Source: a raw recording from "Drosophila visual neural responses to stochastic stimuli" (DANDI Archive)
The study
The authors image neurons of the motion-detection circuit in the optic lobe of living fruit flies by two-photon microscopy while the flies view visual stimuli. They alter ion channel expression in single cell types to ask how the timing of excitatory and inhibitory inputs relates to the speed tuning of the direction-selective T4 and T5 cells.

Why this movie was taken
It is one of many recordings comparing Tm3 neurons (excitatory medulla inputs to T4) in control flies and flies with a channel knocked down. This female carries RNAi against the calcium channel cacophony in Tm3 (Tm3_ArcLD_CacRNAi). The single grey panel shows the voltage indicator ArcLight, which dims slightly on depolarisation; excitation 930 nm. The 59.69 s clip has 195 frames, each averaging 4 raw frames (about 0.31 s), from raw frames 2129-2908 of 8498, so 0 s is not the recording start. Times assume 13 Hz; a series header says 3 Hz, taken to be an error. Stimulus content and times, and scale, are not stored. Frames appear already motion-corrected (black margins or jumps possible), are lightly smoothed, use fixed contrast and are not bleach-corrected. Voltage signals may be too small to see; horizontal stripes or uniform flicker are probably stray stimulus light. No structure is labelled; the picture may be rotated or mirrored.

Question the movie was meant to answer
How does the ArcLight signal of Tm3 neurons with cacophony knocked down behave over time during a visual-stimulus session, and does any change differ between places in the field?

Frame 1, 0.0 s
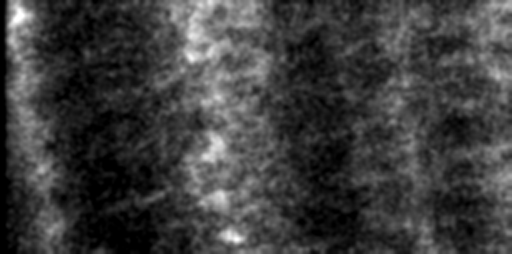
Tm3 neurons carry brightness-increment (ON) information through the fly's optic lobe. From other work, each cell runs through a medulla column, receives input mainly from the lamina neuron L1, depolarises to brightening, and releases acetylcholine onto T4 dendrites in medulla layer M10; its axon continues to the lobula. The timing of this excitation relative to inhibition helps set T4's speed tuning. Cacophony, the fly's main presynaptic voltage-gated calcium channel, supports transmitter release and may also shape the voltage waveform, so its knockdown in Tm3 tests whether this channel helps set the cell's response timing. ArcLight sits in the membrane and should dim slightly when Tm3 depolarises.

Tm3 neurites here form roughly parallel layers: a narrow band at one edge, a broad central band with bright clumps, and weaker bands beyond. The clumps are probably varicosities or densely packed arbors of neighbouring columns. Thin oblique processes cross the dark gap beside the central band, as expected of neurites linking layers, but I cannot assign the bands to specific medulla or lobula layers.

The layered arbors look intact at this scale despite the knockdown. Their voltage state cannot be read from one frame, because brightness also reflects expression, membrane density and focus; this is a mid-session reference, not necessarily rest.

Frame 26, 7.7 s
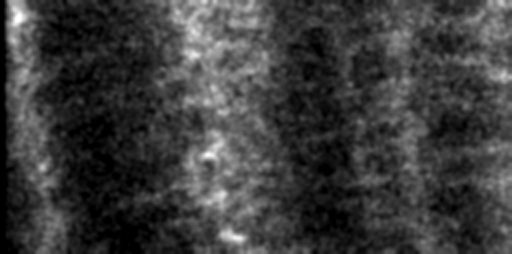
The Tm3 arbors probably depolarise together late in this interval. All layers brighten slightly over the first 2 s, stay near that level to 5.5 s, then dim within one frame at 5.8 s and are still dim at 7.7 s. ArcLight dims on depolarisation, so the direction fits excitation of the population, and a fall held for about 2 s suggests a sustained input such as a lasting step of light. From other work, Tm3 membrane potential rises with luminance (PMC8891015); what the fly saw here is not stored.

The drop is a few percent, about 7% in the edge band and outermost layer but 3-4% in the central band, too small to notice in single frames. It scales with labelled membrane and barely touches the dark gaps, which argues against stray light, and the arbors stay in place, which argues against simple displacement. A brief brain movement near 3.4 s leaves no lasting change.

The brightest central clumps keep their positions, so they are probably fixed, membrane-dense varicosities or packed arbors. Their frame-to-frame flicker, and that of the oblique process beside the band, looks like photon noise.

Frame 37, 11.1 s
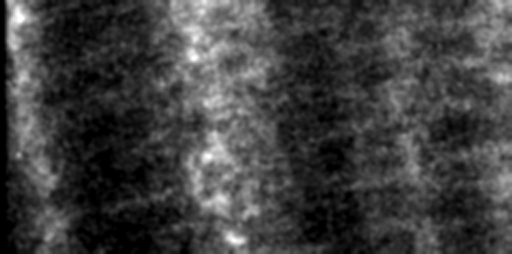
The Tm3 arbors probably repolarise here. Every layer stays dim until about 9.8 s and brightens again from 10.2 s, reaching its earlier bright level by 11.1 s. The dimming that began at 5.8 s therefore lasted about 4.5 s and reversed in all layers together, as expected if a shared input to the population was held and then released. Bleaching cannot explain a signal that returns. Flicker of the brightest clump around 10.5 s is much more irregular and does not follow this course.

The view at 10.5 s says more about anatomy. The oblique process beside the central band becomes distinct just as a thin process of similar slant appears beyond the band, crossing the next gap toward the weaker layer. The two are probably stretches of Tm3 axons running along the column axis and linking successive layers, perhaps of one cell, though I cannot trace them through the dense arbor. The first is fainter but still traceable at 11.1 s, as expected of a lasting neurite seen through photon noise.

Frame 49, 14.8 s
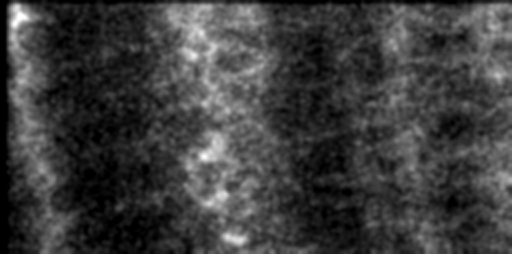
The Tm3 arbors hold their brighter state, the less depolarised direction for ArcLight, from about 11 s to the end of this interval. The layers share this plateau, so the population probably sits near one membrane potential after the earlier dimming. The middle of the central band looks weaker at 14.8 s, and the labelled signal as a whole dips slightly, but only in that frame.

Movement is the likelier cause of that dip. A dark margin appears along one edge at 14.2 s, is widest at 14.5 s and is narrower at 14.8 s, so registration is compensating for a brief shift of the brain, probably from the living fly's own motion. A small accompanying change in depth could alter which membranes are seen. A dark pocket in the central band is clearly rimmed by labelled Tm3 membrane at 14.8 s; it probably holds unlabelled processes of other cells.

The oblique process beside the band stays traceable throughout, as expected of a lasting neurite.

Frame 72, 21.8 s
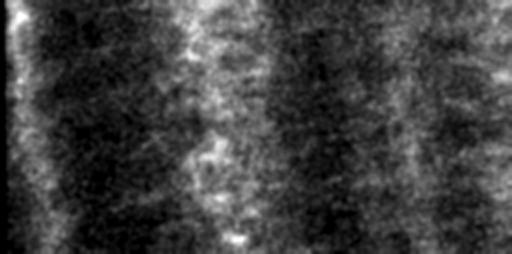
The Tm3 population dims again, the direction of depolarisation. The layers stay bright to 15.7 s, drop together at 16.0 s, and return to the bright level at about 21.5 s. This fall comes about 10 s after the one at 5.8 s, so the arbors are probably following a repeating visual stimulus rather than drifting. The dimming is shallower than the first and eases before the return, from about 3% below average at 16.0-16.6 s to about 1% by 18 s, as if the response partly decayed or adapted.

The margin along one edge is gone by 15.4 s, before the drop, so that movement does not explain it.

The dark pocket in the central band keeps its place and its rim is recognisable at 20.6-21.8 s, so it is probably a fixed gap between Tm3 membranes, filled by other cells. The oblique neurite recurs, clear at 17.2 and 19.4 s, with fainter processes of similar slant in the same gap that probably belong to neighbouring columns.

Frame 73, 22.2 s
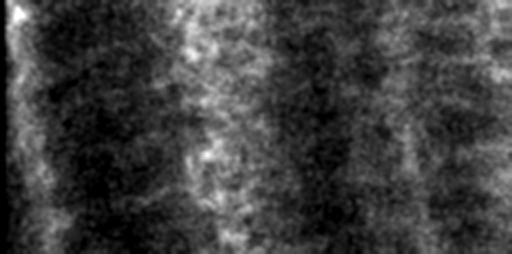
The Tm3 arbors make no voltage change I can identify across this single 0.31 s step; they have just returned to their brighter, less depolarised level, and the small dip from 21.8 to 22.2 s is within frame-to-frame noise. Within the central band, the clump nearest the field's edge weakens by roughly 15% and the labelled rim of the dark pocket becomes patchier, while a spot on the rim brightens. Dimming is the direction ArcLight takes on depolarisation, but this local change is much larger than the few-percent dimming the whole population shows, and neighbouring spots change in opposite directions. Photon noise, perhaps with slight movement, explains them better than synaptic drive to Tm3.

The rim's main bright patches stay essentially in place, so the pocket still reads as a fixed gap between Tm3 membranes. The oblique neurite beside the band is visible in both frames, which supports a lasting process.

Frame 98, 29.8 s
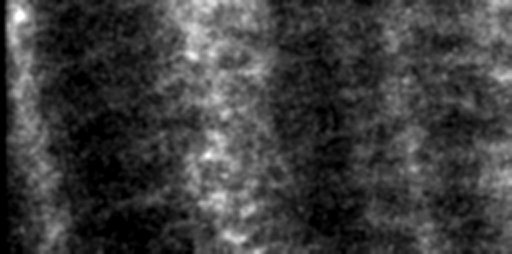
The Tm3 arbors stay in their brighter, less depolarised state until about 27 s, then dim for a third time. This fall is later and more gradual than the steps at 5.8 and 16.0 s: labelled membrane drops from about 2% above its average to about 1% below by 28 s, with a one-frame rebound at 28.6 s. The outermost layer dims least. A third excursion in the same direction, roughly 10-11 s after the second, supports a repeating input to the population, though its strength varies from cycle to cycle or is partly hidden by noise.

The clump near the field's edge that weakened at 22.2 s is back at its usual level by 23.4 s, which supports reading that dip as noise.

Another unlabelled pocket, farther along the central band, recurs in the same place at 23.4, 25.8 and 28.6-29.8 s. Like the first, it is probably a space among Tm3 branches filled by other cells' processes. The oblique neurite is sharp at 23.4 s and fainter between views; at 28.6 s processes of similar slant also appear in both gaps, probably further Tm3 neurites.

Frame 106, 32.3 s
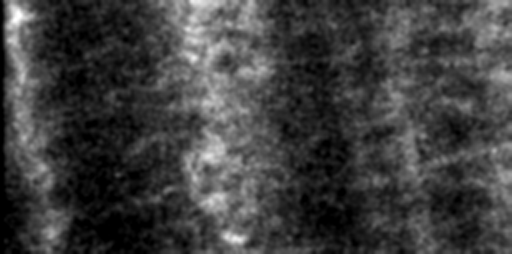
The Tm3 arbors move from their dimmest to their brighter state, the direction of repolarisation. The layers are lowest at 30.2-30.5 s and bright again by 31.4 s, ending the dimming that began near 27 s. A narrow margin at 30.2-30.8 s shows that the brain also shifted, which may deepen the low point. The return to the bright level is shared by all layers and largely persists to 32.3 s, as in the cycles that recovered near 10 and 21 s. A central-band clump that dips by about 10% at 30.2 s and is bright at 31.4 s probably combines this shared change with local noise.

The clearest new view is anatomical. At 32.3 s a thin, straight process runs obliquely from the weaker band beyond the central one toward the outermost band. It is probably a Tm3 axon segment linking these layers, and its slant argues against a stray-light stripe. The oblique neurite on the other side of the central band is sharpest at 31.4 s and patchier at 32.3 s, so the two need not come into view together.

The pocket rimmed by Tm3 membrane is distinct again from 31.4 s, supporting a fixed space among branches.

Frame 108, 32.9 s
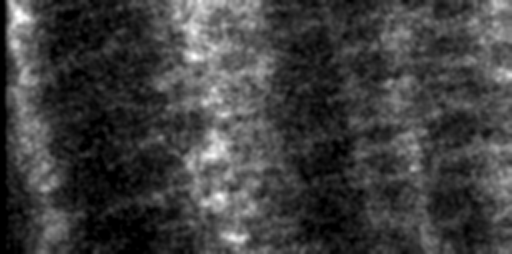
The Tm3 arbors stay in their brighter, less depolarised state over these 0.6 s, with no shared step: each layer keeps its relative brightness. Several spots in the central band look brighter and more compact at 32.9 s. Brightening is the direction ArcLight takes on hyperpolarisation, but this is one frame and the changes are patchy, so photon noise or slight movement is likelier than inhibition of Tm3.

One unlabelled pocket in the central band is clear at 32.3 s, weaker at 32.6 s and nearly filled in at 32.9 s, while the largest clumps stay in place. Noise could fill it, or Tm3 membrane just above or below may have entered the focal plane; so short a view cannot separate these.

The thin process linking the two outer bands is lost at 32.6 s and only faintly suggested at 32.9 s. The oblique neurite on the other side fades too, then returns as a longer, more continuous line. Both are probably lasting Tm3 neurites seen near the noise limit.

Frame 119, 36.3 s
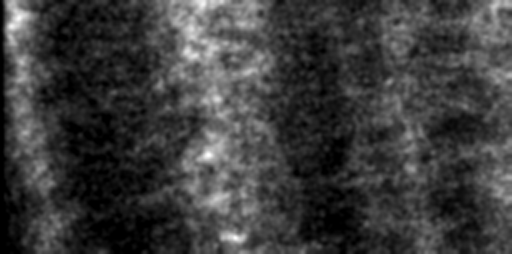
The Tm3 arbors hold their brighter state to 36.0 s and then dim together at 36.3 s, by about 4% in labelled membrane overall and more in the edge band. Dimming is the direction of depolarisation, and this fall comes about 10 s after each of the earlier ones is allowed for (5.8, 16.0 and about 27 s), so it is probably the start of another stimulus-driven response. The large central clump that shrinks to a small bright core at 36.3 s is part of this population-wide change, though its outline also varies with noise. One frame alone cannot show how long the new level will last.

The arbor's structure is steadier than its brightness. An unlabelled pocket in the central band is clearly rimmed by Tm3 membrane at 33.5 and 34.5 s, blurs at 35.1 s and is recognisable again by 36.3 s, as expected of a fixed space among branches. At 33.5 s the oblique neurite is joined by a fainter, roughly parallel process in the same gap, probably from a neighbouring column. Any effect of cacophony loss on response timing stays hidden without a matched control.

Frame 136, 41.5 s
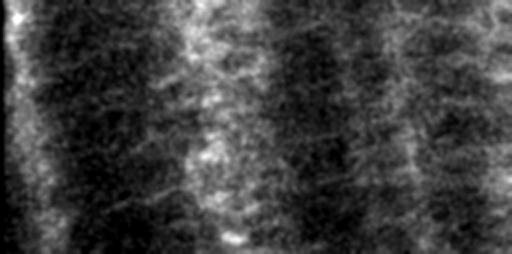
The Tm3 arbors stay dim, the depolarised direction, from 36.3 s to about 40.9 s, then brighten in all layers at 41.2-41.5 s. The low state averages about 2% below the mean and lasts nearly 5 s, so the drop at 36.3 s was a held, population-wide change and not flicker. Bright and dim states of about 5 s each now alternate, as an alternating visual stimulus would produce. Individual clumps still vary on top of this; the one that shrank at 36.3 s looks broad again by 37.2 s while the population remains dim.

The columnar build of the Tm3 population shows best at 41.5 s, as the arbors brighten. The familiar oblique neurite is sharp, and at least two more processes of similar slant cross the same gap at roughly even intervals. The one nearest the upper pocket is already visible at 40.6 s. This spacing is what neurites of neighbouring columns would give, though I cannot confirm one cell per column, and in other work each Tm3 gathers L1 input from several columns (PMC4496578). Fainter oblique processes also appear in the gap beyond the central band.

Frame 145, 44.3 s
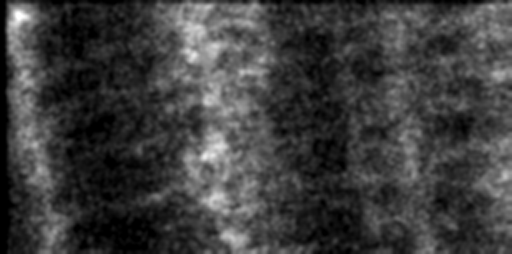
The Tm3 arbors hold their brighter, less depolarised state throughout this interval, and all layers share it. The compact clump at the field-edge end of the central band stays bright through 43.7 s, then looks weaker and more diffuse at 44.3 s. That is the direction of depolarisation, but a dark margin beside the top of the arbors, starting at 44.0 s, marks brain movement, and the picture as a whole is blurred at 44.3 s, so displacement or a slight focus change is likelier.

The oblique neurite and two of its parallel neighbours are sharp at 41.5 s and weaker at 41.8 s, while another process in the same gap is clearer at 41.8 s. They therefore do not fade as one, and photon noise is enough to explain it. The familiar neurite returns by 42.5 s, and at 43.1 s it can be followed faintly across nearly the whole gap to the edge band, supporting its reading as a Tm3 process linking two layers. Around 43.4-43.7 s, labelled membrane also bridges the weaker and outermost bands, probably further linking neurites.

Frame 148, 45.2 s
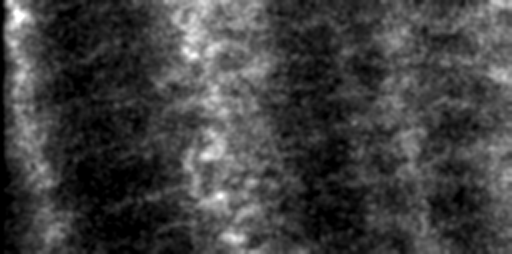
The Tm3 arbors remain in their brighter, less depolarised state. The slight dip at 44.3-44.6 s ends as the brain settles, with labelled membrane about 4% above its average at 45.2 s, and the field-edge clump that looked weak at 44.3 s is compact and bright again by 44.6 s. That dip was therefore not a held depolarisation.

The arbors mainly become better resolved. The margin above them persists at 44.6 s and is gone by 44.9 s. Over the same frames, the lower pocket in the central band regains a crisp rim of Tm3 membrane, and small branch-like profiles separate beside the field-edge clumps. By 45.2 s the oblique neurite is a longer, thinner line, with a fainter parallel process nearer the field's edge, probably from a neighbouring column. A short oblique process also sharpens between the weaker and outermost bands. Such shared sharpening fits brain movement subsiding, with less blur or a better focal plane, rather than Tm3 signalling.

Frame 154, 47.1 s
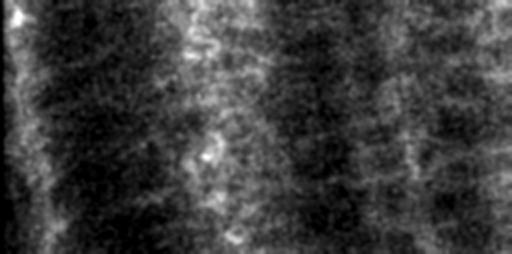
The Tm3 arbors dim again across all layers, the direction of depolarisation. Labelled membrane is about 4% above its average to 45.5 s, falls at 46.5 s and is about 3% below average by 47.1 s. The fall comes about 10 s after the one at 36.3 s, so it is probably another response to a repeating stimulus. The hooked clump midway along the central band dims at 46.5 s along with the rest; its return by 46.8 s, while the population is still lowered, is local noise and does not argue against the shared response.

The clump nearest the field's edge looks cup-shaped at 45.8 s and again at 47.1 s, with a darker centre. Because ArcLight labels membrane, this could be the outline of a swollen Tm3 varicosity, or neurites curving round an unlabelled process; the resolution cannot separate these, and noise may contribute.

The oblique neurite is visible at 46.5 s, has a parallel neighbour at 46.8 s, and is reduced to a short stretch at 47.1 s. No margin accompanies the dimming, so brain movement is an unlikely cause.

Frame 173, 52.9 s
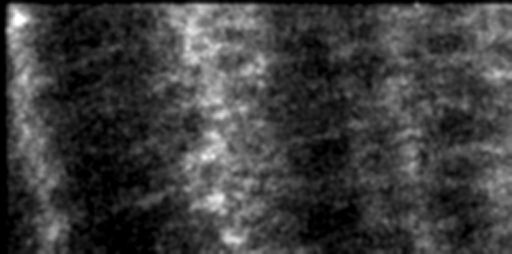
The Tm3 arbors stay dim, the depolarised direction, until about 49.5 s, begin to brighten at 49.8 s and, after a dip at 50.8-51.1 s, hold the bright level from 51.4 s to 52.9 s. The low state has again lasted roughly 3-5 s and is shared by the layers, continuing the alternation. The lowest point, about 5% below average at 49.2 s, coincides with a one-frame margin, so brain movement may deepen it, but the dimming began well before.

The cup-shaped clump nearest the field's edge is a compact bar by 48.0 s and remains solid through most of the interval. Its dark centre was therefore not lasting, which weakens my idea that it outlined a swollen varicosity.

The neurites support a columnar arrangement. At 51.1 s a short oblique process enters the central band from the gap, and fine streaks of similar slant continue within the band. These are probably Tm3 neurites joining their arbors, though I cannot trace one cell through. The familiar oblique neurite is weak at 48.9 s and stands out at 49.5 s. A margin above the arbors at 52.6-52.9 s indicates renewed brain movement.

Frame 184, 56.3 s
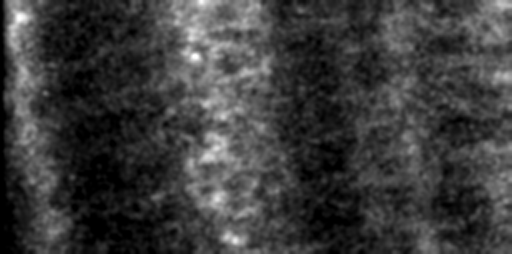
The Tm3 arbors show their sharpest shared dimming here. Every labelled layer is bright, peaking near 54.8 s, and then drops within one frame, from about 4% above average at 56.0 s to about 3% below at 56.3 s. ArcLight dims on depolarisation, so this probably marks abrupt excitation of the population, and it falls about 10 s after the dimming at 46.5 s. The hooked clump in the central band, bright through 55.7 s and weaker at 56.3 s, takes part in this change. A compact spot higher in the band still stands out against it at 56.3 s and is probably a membrane-dense piece of arbor.

The margin above the arbors has gone by 53.5 s and none is present at 56.3 s, so brain displacement does not explain the drop. The oblique neurite is traceable at 53.5-54.2 s, with a short process in the gap beyond the band at 54.2 s, then shrinks to a small patch by 56.3 s. Meanwhile the upper and lower pockets are both rimmed by Tm3 membrane at 56.3 s, so the focal plane has probably not changed much.

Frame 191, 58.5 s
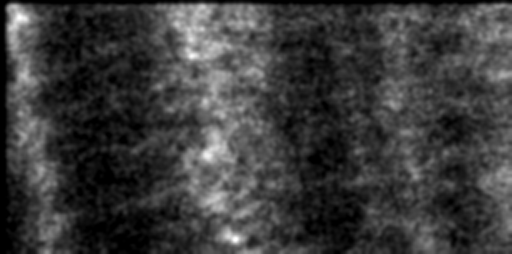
The Tm3 arbors stay dim, the depolarised direction, throughout this interval. Labelled membrane is 3-4% below its average to 57.5 s and eases to about 2% below by 58.5 s, so the abrupt drop at 56.3 s was a held, population-wide change. The slight easing could be decay or adaptation of the response. The hooked clump has a bright core again by 58.2-58.5 s, within its own flicker, while the population is still lowered. The compact spot higher in the central band loses its peak brightness but stays in place as a short bright bar through 58.5 s, as expected of a fixed, membrane-dense piece of Tm3 arbor.

The oblique neurite lengthens from a small patch at 56.3 s to a thin line by 58.2 s, and at 58.5 s a parallel process stands out in the same gap, probably from a neighbouring column. The upper pocket, still rimmed at 57.8 s, looks largely filled in by then. A margin above the arbors from 58.2 s, widest at 58.5 s, indicates brain movement that may contribute to these last changes, but the dimming began about 2 s earlier.

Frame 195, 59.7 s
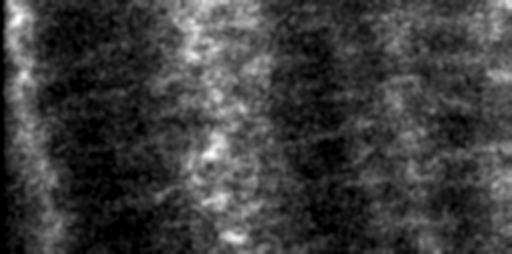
The Tm3 arbors remain in the dimmed, depolarised direction to 59.4 s and brighten at 59.7 s; with the clip ending there, I cannot tell whether this is a recovery or one frame of noise. The hooked clump softens at 59.1-59.4 s and is compact again at 59.7 s, following the same course.

The margin above the arbors has gone by 59.1 s. At 59.7 s Tm3 membrane rims a small pocket beside the hooked clump, the familiar oblique neurite is a short, kinked line reaching the central band, and thin processes of similar slant appear in the gap beyond the band, probably Tm3 axon segments.

Over the minute, then, the knockdown arbors stay layered while their ArcLight signal alternates between brighter and dimmer states of about 5 s, a cycle of about 10 s. The change is about 3% in the central band and 5-6% in the edge and outermost bands, and one end of the outermost band hardly takes part. This probably reports Tm3 depolarising repeatedly to a stimulus. Whether cacophony loss alters its timing would need the stimulus record, faster averages and more control flies.

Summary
Tm3 neurons carry brightness-increment signals through medulla columns to T4 dendrites; from other work, their membrane potential rises with luminance and they excite T4 through acetylcholine (PMC8891015). Cacophony supports transmitter release and may shape the voltage waveform. ArcLight in the Tm3 membrane dims on depolarisation.

In these knockdown neurons, the parallel layers stay in place while the ArcLight signal alternates between brighter and dimmer states, with a cycle of about 10.1 s. All layers fall together near 5.8, 16.0, 27, 36.3, 46.5 and 56.3 s and recover near 10, 21, 31, 41 and 50-51 s. The change is a few percent, scales with labelled membrane and barely touches the dark gaps. It probably reports the population depolarising to a repeating stimulus. On top of it lies photon noise: single clumps, pockets and oblique neurites flicker independently from frame to frame. Brief brain movements, clearest near 3.4, 14.5, 44.3, 52.9 and 58.5 s, do not follow the 10 s cycle.

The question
The movie answers the question in part. The Tm3 ArcLight signal is rhythmic: compare the averages of 0.7-5.5 s with 5.8-9.8 s, or 51.4-56.0 s with 56.3-59.4 s. The falls are abrupt in several cycles, often within one 0.31 s frame, and the low state is held for most of 5 s with only slight easing. The fall near 27 s is later and weaker. Beneath the rhythm, the layers lose roughly 1-6% over the minute, most in the outermost band, as bleaching or slow drift would produce.

Place matters. After allowing for background, the swing is about 6% in the edge band, 3% in the central band and 5% in the weaker and outermost bands, with no clear delay between layers. The end of the outermost band on the side of the field-edge clump hardly changes. Unequal stimulation, membrane potential or unresponsive background signal could each cause this.

Rhythms of about 10 s also appear in one control fly and in other knockdown flies of the dataset, which favours a stimulus over a private rhythm of this fly. In that control the dimming is sharper and decays faster, but another knockdown fly also decays fast, so one fly of each kind cannot show an effect of cacophony. Stimulus times are not stored, so which phase was light is inferred. Slow depth changes, or acidification, since ArcLight is also pH-sensitive, are not fully excluded.

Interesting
1. In this fly the dim state is nearly a plateau for 5 s (for example 36.3-40.9 s). It could mean that Tm3 depolarisation is sustained under a held stimulus, perhaps prolonged by cacophony loss. I am confident of the plateau and unsure of its cause. Stimulus-aligned averages from many control and knockdown flies would test it.

2. The layers swing by different amounts (3-6%), and one end of the outermost band hardly does. This could reflect voltage differences along the Tm3 cell, or which columns the stimulus covered. Confidence is good for the difference, low for its meaning. Mapping receptive fields with local stimuli while imaging each layer would test it.

3. Oblique processes cross the gap beside the central band at roughly even intervals, clearest at 41.5 s and present throughout when frames are averaged. They are probably Tm3 neurites of neighbouring columns, which would allow column-by-column voltage analysis. Confidence is moderate. A z-stack with sparse labelling would test it.

